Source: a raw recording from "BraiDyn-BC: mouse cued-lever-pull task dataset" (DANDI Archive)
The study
25 water-restricted, head-fixed mice trained over 15 sessions to pull a lever with the right forelimb within 1 s of a tone and hold it for water, during wide-field imaging of dorsal cortex.

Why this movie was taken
It is one of many recordings relating cortex-wide activity to behaviour across learning, not chosen for its content. Awake male VG1-GC#85 (VGluT1-Cre::Ai162, 127 days), day 15 of 15; 59 of 91 trials rewarded. GCaMP6s in excitatory neurons, through intact skull, reports population calcium, not single cells. Olfactory bulbs top, visual cortex bottom, left hemisphere left. Left panel: blue-excited fluorescence, fixed contrast. Right: blue minus violet dF/F, reducing blood-flow signals (some remain on vessels), against each pixel's 25th percentile in this clip; black -7.9%, white +23.5%. 199 frames, 0-59.4 s, about 0.3 s each (9 raw frames averaged), blurring faster events. Scale not recorded. Tones (0.2 s): 8.9, 18.1, 39.7, 51.0 s (successful pulls); 3.9, 30.3 s (pull too short). Water: 9.3, 18.8, 40.5, 51.8 s. Lever-pull bouts: 3.9-5.0, 9.2-10.5, 13.6-14.7, 18.6-26.4, 30.7-31.6, 33.7, 35.7-36.0, 40.3-42.8, 44.5-45.6, 46.9-47.1, 51.6-59.4 s. Licking accompanies many bouts.

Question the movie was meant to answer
How, if at all, does activity across dorsal cortex vary with tones, pulls, licking, water and body movement in a trained mouse?

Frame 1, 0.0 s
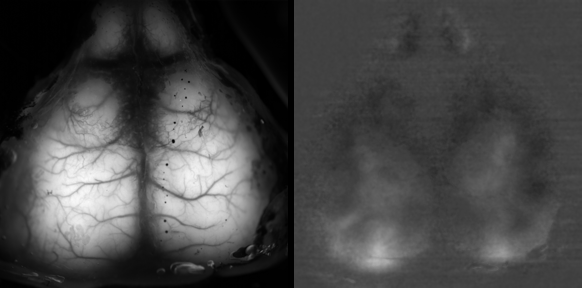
The excitatory neurons of this mouse's dorsal cortex form a sheet of linked areas in each hemisphere: frontal and motor cortex behind the olfactory bulbs, then somatosensory cortex, with retrosplenial cortex along the midline and visual cortex at the back. Action potentials and synaptic input let calcium into these cells, where it binds GCaMP6s and raises fluorescence. Each point therefore sums many cell bodies and processes, and GCaMP6s' slow decay outlasts the spiking. Callosal fibres and shared thalamic and neuromodulatory input normally keep the hemispheres closely matched. In a trained mouse, tone, forelimb pull, licking and reward could each engage different areas, but they follow one another so quickly that their signals may overlap. General movement and arousal are also known to drive much of the cortex.

At this moment, before any tone or recorded pull, activity is uneven. Posterior visual cortex is the most active region on both sides, somewhat more so on the left, while the central somatosensory-parietal territory is modestly raised and frontal-motor cortex sits at or slightly below its low reference level. This is probably spontaneous or visually related activity in a waiting animal; its behavioural state cannot be read from the frame. The bright raw fluorescence mostly reflects indicator expression and illumination, interrupted where vessels absorb light.

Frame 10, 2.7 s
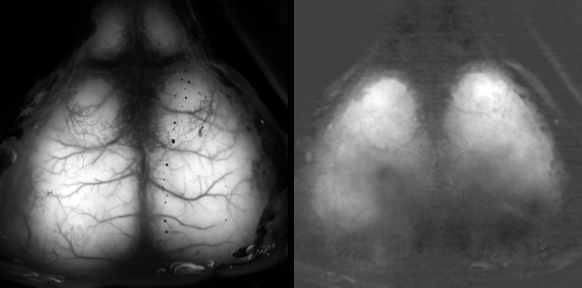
Excitatory neurons in frontal-motor cortex of both hemispheres have become strongly active, more than a second before the first tone and recorded pull (both 3.9 s), so neither can have triggered this rise. It followed a lull: by 0.9 s calcium had fallen below the low reference level across most non-visual cortex, deepest in central somatosensory-parietal areas. Frontal-motor cortex began recovering at 1.2 s and jumped by about 15 percentage points into the 1.5 s frame. Lateral somatosensory cortex followed, earlier and more strongly on the left, while the earlier visual activity faded and medial posterior cortex stayed low.

The near-simultaneous bilateral frontal onset suggests shared thalamic, callosal or neuromodulatory drive. No lick is recorded before 3.9 s, and the load sensor reads only 0.2-0.3 of its session average from 0 to 4 s, so licking or gross body movement is an unlikely source. Anticipation in a still, waiting mouse is probable: in another trained task, motor cortex falls as overt movement drops, then rises before the expected stimulus (PMC8186564). A spontaneous wave, or whisking that a load sensor may miss, remains possible.

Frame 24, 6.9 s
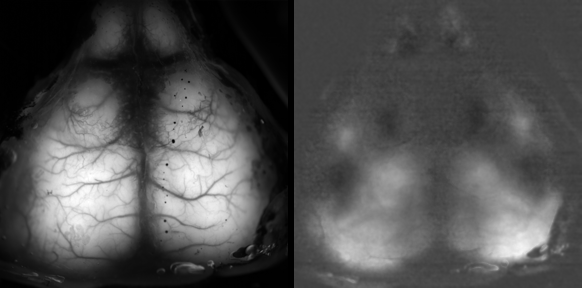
Activity passes from frontal-motor cortex through somatosensory cortex to visual cortex over about four seconds, nearly in parallel in the two hemispheres. Frontal-motor neurons peaked near 3.3 s, when lateral somatosensory cortex also flared, still before the tone, short pull and first recorded licks, all at 3.9 s. By 4.2 s, calcium had spread into central limb and trunk somatosensory territory while frontal signal was already falling. That central activity outlasted the pull, with a bright medial patch on both sides at 5.4 s.

The load sensor rises from 0.3 to 1.5 of its session average as limb cortex takes over, so limb feedback and postural movement probably contribute. The bilateral pattern shows no left-sided dominance, as right-forelimb activity alone might give, and tone, pull and licking cannot be separated. No water was delivered, so reward consumption is not needed to explain the sequence.

The olfactory bulbs rose from 4.8 to 6.3 s, after licking began, then faded; sniffing-related mitral/tufted activity or residual blood signal could explain this. By 6.9 s, frontal and lateral, probably whisker-related, areas are quiet, while visual cortex is active, as it was at the start.

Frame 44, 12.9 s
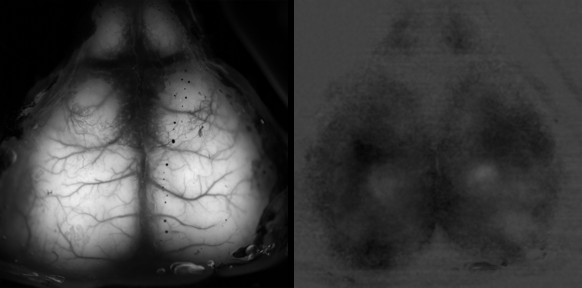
Dorsal cortex first falls into a lull, then repeats its front-to-back sequence around a rewarded trial, then falls quiet again. Visual cortex stays active to 8.1 s, more strongly on the right, while frontal, lateral and limb cortex sink below reference by 8.4 s and limb cortex reaches its trough at 8.7 s. Only at 9.0 s are frontal-motor neurons bright on both sides, up nearly 14 percentage points in one frame, with compact lateral somatosensory patches. This jump falls between the tone (8.9 s) and the early pull (9.2 s), so unlike the first rise it did not clearly lead the tone. A tone response, preparation and the pull itself are too close to separate.

By 9.9 s, after water and with licking under way, activity has shifted into central somatosensory cortex and back into visual cortex. The right side forms a long band, probably spanning forelimb and hindlimb areas, while the left has a compact medial patch. The right-forelimb pull alone would favour the left, so licking, posture or the other limbs probably contribute. This activity and a bulb rise outlast the pull.

Between 12.0 and 12.9 s nearly all areas drop below reference, sparing a faint right central patch. The load sensor falls from 1.5 to 0.3 of average over the same seconds, so the drop fits movement-related drive ending, with residual blood signal possibly deepening it.

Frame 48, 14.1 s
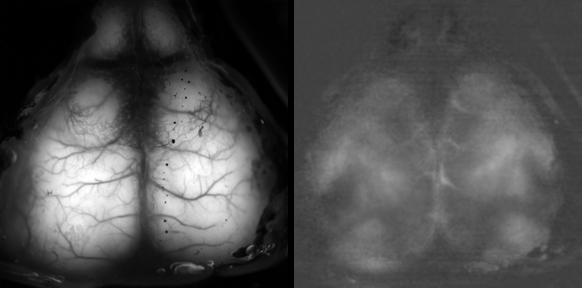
Frontal-motor cortex leads dorsal cortex out of the lull, this time around a lever pull that no tone prompted and no water followed. At 13.2 s frontal-motor neurons, more strongly on the right, begin to rise while calcium in central and lateral somatosensory cortex sinks to its lowest, just before the recorded pull and first licks (both 13.6 s). The load sensor averages only 0.3 of its session mean from 12 to 14 s, so this start fits preparation better than vigorous body movement.

By 13.8 s lateral, probably whisker or face, somatosensory cortex is active on both sides. At 14.1 s the frontal signal is fading as central limb territory brightens, consistent with sensory feedback from the pull and licking now under way. The right posterior visual area rises by 13.5 s, before somatosensory cortex, so the sequence is not strictly front to back.

The tone and water are therefore unnecessary for this pattern. Pulling and licking start together here and cannot be separated. Sharp branching signals along the midline follow vessels and appear as licking starts, as they did faintly near 4.2 and 9.6 s; they probably reflect blood or tissue displacement, not neurons.

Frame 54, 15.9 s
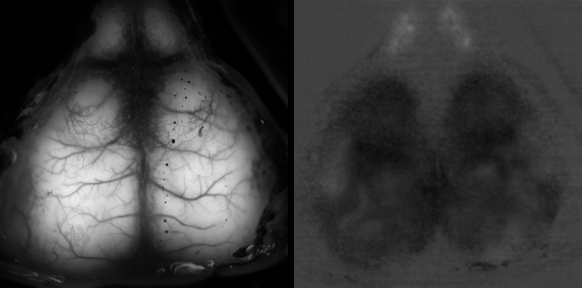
Dorsal cortex completes the front-to-back sequence after this unprompted pull, then drops abruptly into another lull. Frontal-motor activity is nearly gone by 14.4 s, while limb somatosensory cortex stays active on both sides beyond the end of the pull (14.7 s). On the right, an oblique band narrows to a medial, probably hindlimb or trunk, patch by 15.3 s, suggesting feedback moving from forelimb toward postural movement. Visual cortex remains active, and a lateral, probably barrel, territory stays low inside a brighter surround.

At 15.6 s retrosplenial cortex falls below reference first, as the lateral patches briefly stand out, on the right filling that low territory. By 15.9 s almost all cortex is low, frontal areas especially. So fast and bilateral a fall suggests withdrawal of shared drive, although blood volume rising after the activity could deepen it.

The olfactory bulbs rise from 14.4 s, peak near 15.3 s and are still raised, so the lull is not a uniform loss of signal; sniffing is a possible cause.

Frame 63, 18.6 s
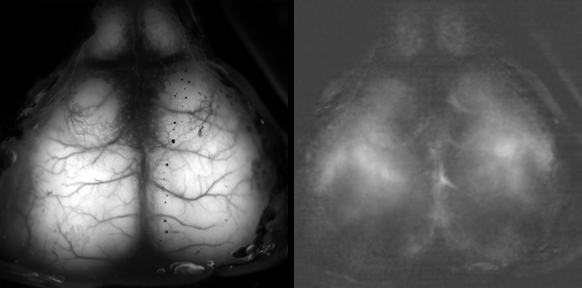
Dorsal cortex leaves this lull in patches and is already active when the tone sounds (18.1 s). Calcium reaches its lowest in frontal and anterolateral cortex at 16.2 s. By 16.8 s medial frontal neurons, probably in secondary motor cortex, recover on both sides together with lateral, probably barrel, patches, while anterolateral, possibly orofacial, cortex stays deeply low. This staggered return suggests area-specific inputs as well as shared drive. Frontal-motor cortex is bright throughout by 17.4-17.7 s, so the tone did not start it. The load sensor is almost silent from 16 to 18 s (0.1 of average) and no lick is recorded, which favours anticipation or another internal signal over gross movement. This tone and the previous one came 3.4 and 3.9 s after the lever was last released, so its timing may be partly predictable.

A left central, probably limb, patch appears by 16.8 s and strengthens by 18.0 s with little match on the right. This fits right-forelimb preparation or slight adjustment before the recorded pull (18.6 s), though it is not proof.

At 18.6 s frontal signal is fading as somatosensory bands brighten on both sides, probably from whole-body and facial movement plus limb feedback. The bulbs, dim by 17.7 s, rise again. The sharp midline signal follows vessels and again comes as licking starts (18.7 s).

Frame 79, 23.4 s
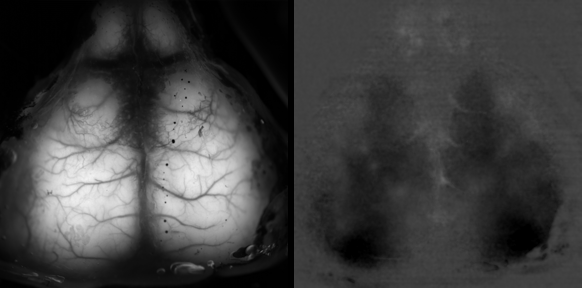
Somatosensory cortex dominates just after water (18.8 s), then dorsal cortex falls into another lull although the recorded lever bout continues to 26.4 s. Lever displacement alone therefore does not sustain the activity; the mouse may be holding the lever still.

From 19.5 to 20.1 s, limb territory is brightest on the right, the same side as the pulling forelimb, so left-limb or postural feedback probably contributes. Lateral, probably barrel, patches stay low within it. Limb activity remains strong two seconds after the pull began, longer than after the unrewarded pull at 13.6 s, which could reflect drinking, the longer hold or reward. By 21.0 s it has narrowed to oblique bands, and by 21.9 s to a compact medial, probably hindlimb, patch, again stronger on the right. Anterolateral, possibly orofacial, cortex remains active to 22.5 s, more than two seconds after the last recorded lick (19.9 s). Spout licking therefore cannot maintain it directly; swallowing, grooming-like face movement or persistent activity could. The bulbs peak around 20.1-21.0 s and fade.

At 22.5 s retrosplenial cortex stands out on both sides, whereas it led the previous fall. By 23.4 s nearly all areas are low, deepest in posterolateral visual cortex rather than frontally, so lulls differ in which inputs withdraw, though blood signal may contribute.

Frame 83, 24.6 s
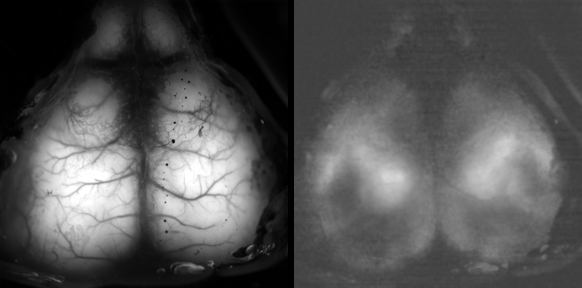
Somatosensory cortex, rather than frontal-motor cortex, leads dorsal cortex out of this lull, with no new tone or water and the same lever bout still running. A new lick bout begins at 23.5 s and lasts to 24.3 s, so orofacial movement accompanies the recovery. By 23.7 s calcium is rising in anterolateral and lateral areas on both sides, while visual cortex is still deeply low. Limb territory strengthens through 24.0-24.3 s, and frontal cortex rises only modestly, so licking and limb-cortex activation do not oblige a strong frontal lead. Licking, with postural or limb adjustment during the hold (load sensor 1.0 of average), probably supplies this input.

By 24.6 s the right hemisphere keeps a long oblique band, probably from forelimb toward hindlimb, while activity on the left concentrates in a medial patch. The left barrel territory stays low inside a brighter surround, and visual cortex recovers last, to just above reference.

A branching midline signal at 23.4-24.0 s follows vessels, starts with the licking and vanishes by 24.3 s, suggesting blood or tissue displacement rather than retrosplenial firing. The bulbs brighten briefly alongside it, so that rise may not be purely neuronal.

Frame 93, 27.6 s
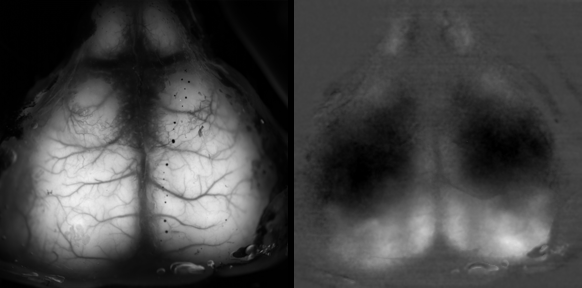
Activity in dorsal cortex shifts from limb somatosensory to posterior areas as the long lever bout ends (26.4 s), and the somatomotor territory then falls into a deep lull. The oblique limb bands narrow by 25.2 s and weaken by 25.5-25.8 s, while the lever bout is still running. They then rise again to about 10-14% by 26.4 s, as the lever is released, so a brief limb or postural movement probably accompanies the release. With this second rise posterior medial cortex, probably retrosplenial and medial visual, brightens on both sides from 26.1 s, and visual cortex joins.

Posterolateral patches peak at 26.4-26.7 s, much more strongly on the right. Their position fits posterior barrel or neighbouring auditory or higher visual cortex. Whisking or lever-return sound could contribute, but the right patch was already rising just before the bout ended, and no tone sounded or lick was recorded.

By 27.6 s somatosensory and adjoining motor cortex are far below reference, while retrosplenial and visual cortex remain active. Unlike the 23.4 s lull, this one spares these posterior areas, arguing against a uniform loss of drive, though residual blood signal may deepen the trough. The bulbs peak at 26.7 s and fade, possibly with sniffing.

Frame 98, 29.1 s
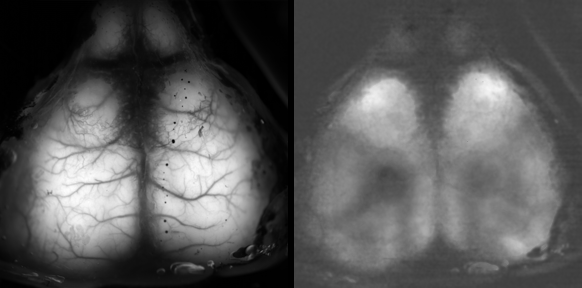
Frontal-motor cortex again leads dorsal cortex out of a lull, over a second before the next tone (30.3 s) and pull (30.7 s), with no lever bout under way. Calcium in anterolateral and lateral somatosensory cortex stays deeply low on both sides at 27.9 s. By 28.2 s medial frontal and central areas have rebounded sharply, while a lateral, possibly orofacial, zone lags. Such abrupt bilateral recovery suggests returning shared drive, with local inputs setting the order. No lick is recorded and the load sensor reads 0.2 of average from 28 to 30 s, so the frontal rise again comes while the mouse is nearly still; anticipation or spontaneous internal drive is more likely than gross movement.

Frontal-motor neurons strengthen to about 19% by 29.1 s and lateral somatosensory cortex joins, while visual activity weakens. Retrosplenial cortex stays at roughly 9-14% throughout, so the waiting state here engages the posterior midline as well as frontal cortex. Central, probably limb, cortex instead dips again at 28.8 s, more deeply on the left, and is only partly recovered by 29.1 s. As at 13.2 s, this territory is low while frontal cortex rises, which fits still limbs; local suppression or residual blood signal could contribute. The bulbs remain weak, so they need not accompany frontal activation.

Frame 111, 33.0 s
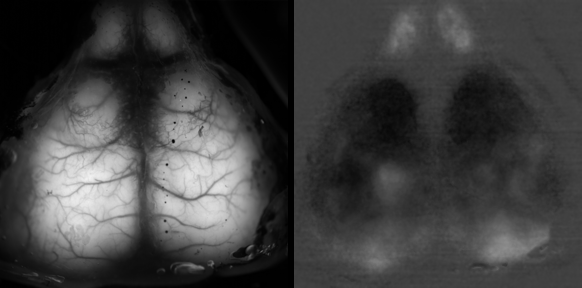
Dorsal cortex runs its front-to-back sequence again around this failed trial, then collapses into a lull. Frontal-motor activity dips to about 6% by 30.0 s, when small anterolateral, possibly orofacial, patches fall below reference on both sides. In the frame that includes the tone and the first recorded licks (30.3 and 30.4 s) it jumps by about 11 points, together with lateral, probably barrel, cortex. The earlier frontal rise preceded the tone, but this second step could be a tone response, lick initiation or preparation for the pull at 30.7 s. Central limb territory is still low.

By 31.2 s, during the pull and licking, limb and anterolateral cortex light up on both sides and visual cortex joins as the frontal signal fades. The limb bands outlast the pull, then narrow by 32.4 s to a compact medial patch, brighter on the left. Earlier medial patches often favoured the right, so the bias is not fixed by the pulling limb; varying posture may set it.

By 33.0 s frontal cortex is lowest and visual cortex is spared, as at 27.6 s. The bulbs peak near 32.1 s without water, so reward is unnecessary for their rise; sniffing is possible.

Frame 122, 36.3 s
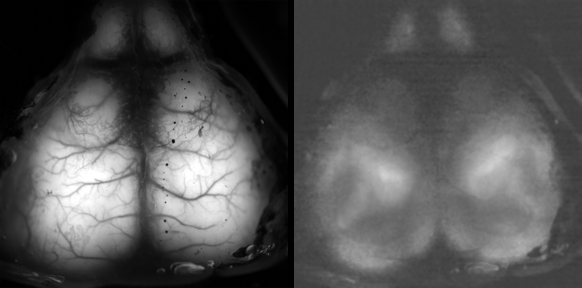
A compact patch of left medial somatosensory cortex, probably hindlimb or trunk, stands out while the rest of dorsal cortex sinks into one of its deepest lulls. The patch strengthens by 33.6 s, around a brief lever displacement (33.7 s), with a weaker partner on the right and slight bilateral retrosplenial activity. By 34.8 s anterolateral and somatosensory cortex are far below reference. The left patch dips slightly below reference too, but stays about 4-5 points above its surroundings, and is clearly raised again at 35.1 s, when its mirror position on the right is a dark spot. Such focal, one-sided persistence suggests continuing input from the right hindlimb or trunk, perhaps a held posture, added to a falling shared drive.

Medial frontal cortex recovers before lateral areas by 35.1 s. At 35.4 s frontal-motor neurons jump by about 10 points as licking begins (35.3 s), just before the next lever bout (35.7 s), and lateral somatosensory cortex is raised on both sides; the sharp midline signal follows vessels and again comes at lick onset. By 36.3 s frontal activity has faded, while both limb bands, visual cortex and the bulbs are active, again without tone or water.

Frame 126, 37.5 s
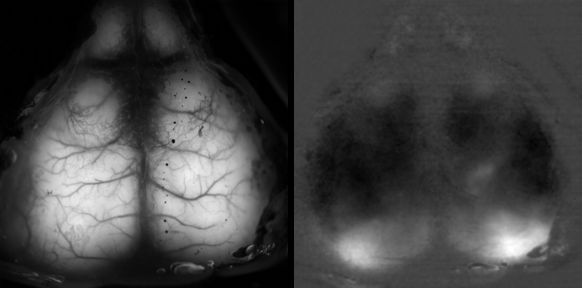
The lull now sweeps dorsal cortex from front to back, following the same route as the activity before it, while visual cortex becomes the most active area. After the lever bout (ended 36.0 s), anterolateral frontal-motor neurons start to fall by 36.6 s and are lowest at 37.2 s. Limb somatosensory signal fades over the same second, and by 37.5 s the trough has moved back into lateral and central somatosensory cortex as the frontal poles begin to recover. So drive is probably withdrawn and restored area by area, though GCaMP6s decay and residual blood signal also shape the fall.

A small oblique patch of right limb cortex survives within the trough, whereas the left hemisphere kept one in the previous lull. Continuing input from a left limb, perhaps a changed posture, could explain the switch.

Posterior visual neurons strengthen from 36.6 s on both sides, more on the right, without tone or water; eye movement, visual input or lingering arousal are possible causes. The bulbs peak near 36.6 s and are almost quiet by 37.5 s.

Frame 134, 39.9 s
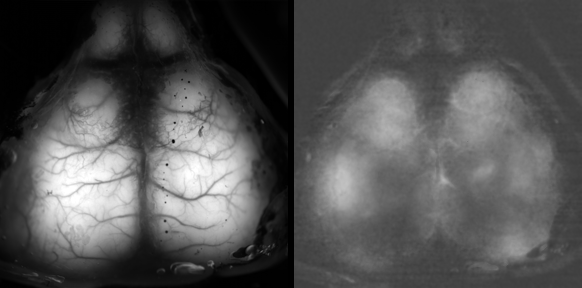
Frontal-motor cortex leads dorsal cortex out of the lull before the tone (39.7 s) and the rewarded pull (40.3 s), so neither started this rise. Medial frontal neurons, probably secondary motor, recover on both sides by 38.4-38.7 s, while anterolateral, possibly orofacial, cortex stays deeply low until at least 39.0 s. At 39.3 s activity jumps by about 12 points to fill frontal-motor cortex; lateral, probably barrel, patches follow by 39.6 s. The load sensor is at its lowest (0.1 of average from 38 to 40 s) and no lick is recorded until 39.9 s. This favours anticipation or spontaneous internal drive over body movement, with whisking untested; each recent tone has come 3.4-3.9 s after the last lever bout ended, so waiting time could guide the mouse.

Left central limb cortex, opposite the pulling forelimb, is a focal trough until 39.6 s and rises just above reference by 39.9 s, as licking starts. Early limb adjustment, licking or a tone response could lift it, but the timing cannot separate them. The small right limb patch persists throughout, which would fit a held left-limb posture.

At 39.9 s the left barrel patch is brightest and the bulbs recover from a dip. The sharp midline signal follows vessels and again comes at lick onset.

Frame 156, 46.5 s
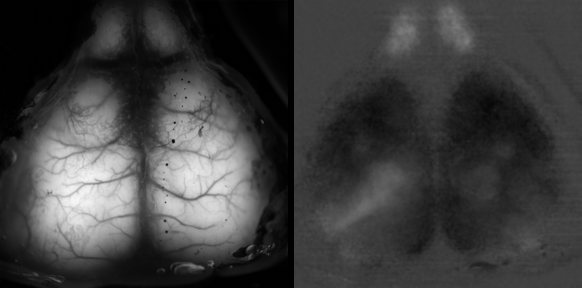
Dorsal cortex runs two limb-somatosensory episodes, one around the rewarded pull and one around an unprompted bout, then falls into a deep lull. By 41.1 s, after water (40.5 s), frontal activity has given way to limb and anterolateral cortex on both sides. The right forelimb territory is brightest, near 20% at 42.0-42.3 s, although the pulling forelimb projects mainly to the left, so left-limb or postural feedback probably contributes; the load sensor is near twice its average. Barrel territory is low within the active surround by 42.0 s. Anterolateral, possibly orofacial, cortex is still active at 43.2 s, after both the last recorded lick (41.6 s) and the lever bout (42.8 s), as it was after the 18.8 s water. This late activity is not spout licking itself; swallowing, other face movement or persistent activity could sustain it.

At 44.4 s most activity has gone, sparing a left medial limb patch and right visual cortex. By 45.3 s, during the unprompted bout with licking (44.5-45.1 s), a weaker version of the limb pattern returns, so neither tone nor water is required. It fades below 3% about 2 s after bout onset, compared with 3.5 s in the rewarded episode, whose lever bout was longer.

At 46.5 s frontal-motor cortex is deeply low, while a left oblique band, probably trunk to posterior parietal cortex, persists, suggesting continuing local input. The bulbs, weak at 45.3 s, peak at 45.9 s and are still bright, so they are not tracking frontal drive; sniffing is possible.

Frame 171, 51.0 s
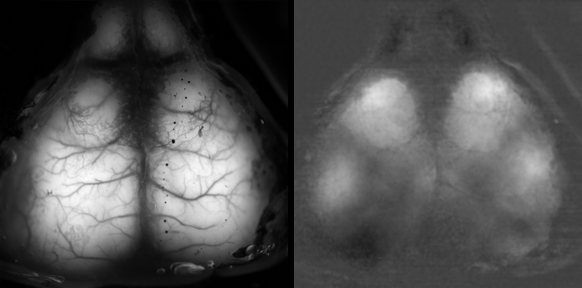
Frontal-motor cortex becomes active on both sides and stays active for over two seconds before the tone (51.0 s), with no lever bout under way and limb cortex never taking over. After the brief displacement (46.9-47.1 s) calcium shows only weak patches. By 48.0 s somatosensory cortex is in a very deep lull, deepest on the right, while visual cortex is less affected. Frontal-motor neurons then rebound by about 18 points within a single 0.3 s frame at 48.3 s, the steepest rise so far, leaving a right central limb trough at 48.6 s.

The load sensor reads 0.1 of average from 48 to 50 s and 0.5 from 50 to 52 s, and no lick is recorded before 51.3 s. Prolonged frontal activity therefore runs in a nearly still mouse with limb cortex weak, much as in the first two-second phase before the 3.9 s tone. This supports limb feedback as a separate, movement-linked input and makes anticipation or spontaneous internal drive the better guess for the frontal phase.

Lateral, probably barrel, patches strengthen on both sides by 50.4-51.0 s, which fits whisking. Visual cortex is low, especially on the left at 49.5 s, and the bulbs stay near reference. After sagging to 11% at 50.7 s, frontal signal steps up by 7 points in the frame that includes the tone. That may be a fast tone response, but equal or larger steps have occurred without a tone, as at 35.4 and 48.3 s.

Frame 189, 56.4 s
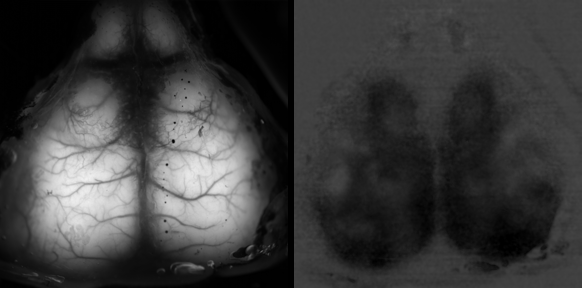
Dorsal cortex passes from frontal-motor to somatosensory activity around this rewarded pull, then falls into a near-global lull while the lever bout (from 51.6 s) continues. By 51.9 s, almost at water (51.8 s) and with licking already under way (51.3-53.3 s), frontal signal has dropped and limb and anterolateral cortex are bright, more on the right. By 52.8 s parts of anterolateral frontal cortex fall slightly below reference, and the right forelimb territory peaks near 52.8-53.7 s, when the load sensor is at its highest (2.1 times average). The left medial limb patch catches up by 53.7 s, fitting postural input from several limbs rather than the pulling forelimb alone. Barrel territory stays low inside the active surround, perhaps from reduced whisking or local suppression.

Forelimb cortex stays raised for 3.4-4.8 s after pull onset in the four rewarded pulls, but 1.5-3.0 s in the five main unrewarded ones. Drinking, more body movement or longer lever holding could prolong it, so this is not a pure reward signal.

The bulbs are bright at 53.7-54.6 s but below reference by 55.5 s. Sniffing could explain the rise. Visual cortex then falls ahead of limb cortex, and by 56.4 s medial frontal, retrosplenial and visual areas are deeply low, with lateral somatosensory patches relatively spared. As at 23.4 s, holding the lever does not sustain activity; the load sensor has fallen to 0.7, so movement-related drive has probably waned, with blood signal possibly contributing.

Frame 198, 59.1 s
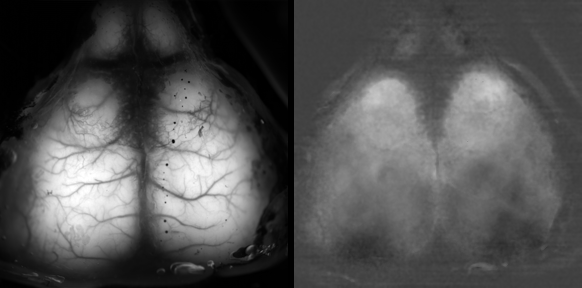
Frontal-motor cortex leads dorsal cortex out of this lull in two steps, with no new tone or water and the lever bout still running. At 57.3 s frontal-motor and anterolateral neurons flare on both sides, with small lateral somatosensory patches, while everything behind stays deeply low. By 57.6 s the anterolateral part, possibly orofacial, has fallen below reference, but medial frontal cortex, probably secondary motor, stays raised and retrosplenial cortex has recovered. A brief movement or burst of shared drive could cause the first step. So fast a fall is abrupt for GCaMP6s decay alone, so residual blood signal or motion may contribute.

From 58.2 to 59.1 s frontal activity builds and spreads to most of the cortex. The last recorded lick was at 53.3 s and the load sensor falls to 0.3 of average, so this build-up is again unlikely to come from licking or gross movement. A right central limb trough persists, and visual cortex recovers last. The bulbs, low until 57.6 s, recover only slightly. Across this clip, strong frontal activation mostly occurs while the mouse is still, often before a tone or pull, whereas limb activation follows body movement. Anticipation or spontaneous internal drive is therefore the better guess for frontal cortex, and movement feedback for limb cortex.

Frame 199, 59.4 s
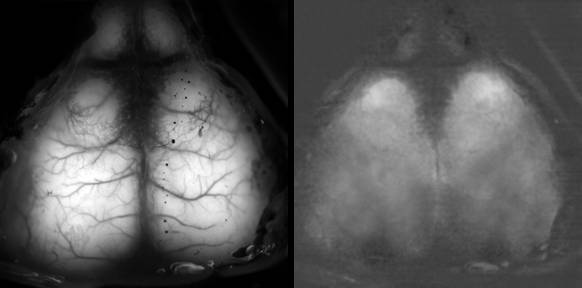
Somatosensory and visual cortex are now catching up with frontal-motor cortex, so the recovery from the lull is spreading backward as the clip ends. In the right hemisphere, the central limb trough partly fills, and lateral, probably barrel, cortex and a more medial patch, perhaps hindlimb or trunk, brighten. The low posterolateral visual territory rises toward its surroundings, and the left hemisphere shows a similar but weaker recovery. Medial posterior cortex, probably retrosplenial and medial visual, rises little and now looks low beside its neighbours, so the returning drive is not uniform.

Frontal-motor neurons remain active on both sides, most strongly at the frontal poles, and the bulbs stay weak. The load sensor averages only 0.3 of its session mean over these last two seconds and no lick is recorded, so shared internal drive or whisking fits better than strong limb feedback, although a movement just beginning would be hidden in that average. The lever bout has been running throughout, with no new tone or water, so none of these marks the change. The recording stops before showing whether limb activity takes over.

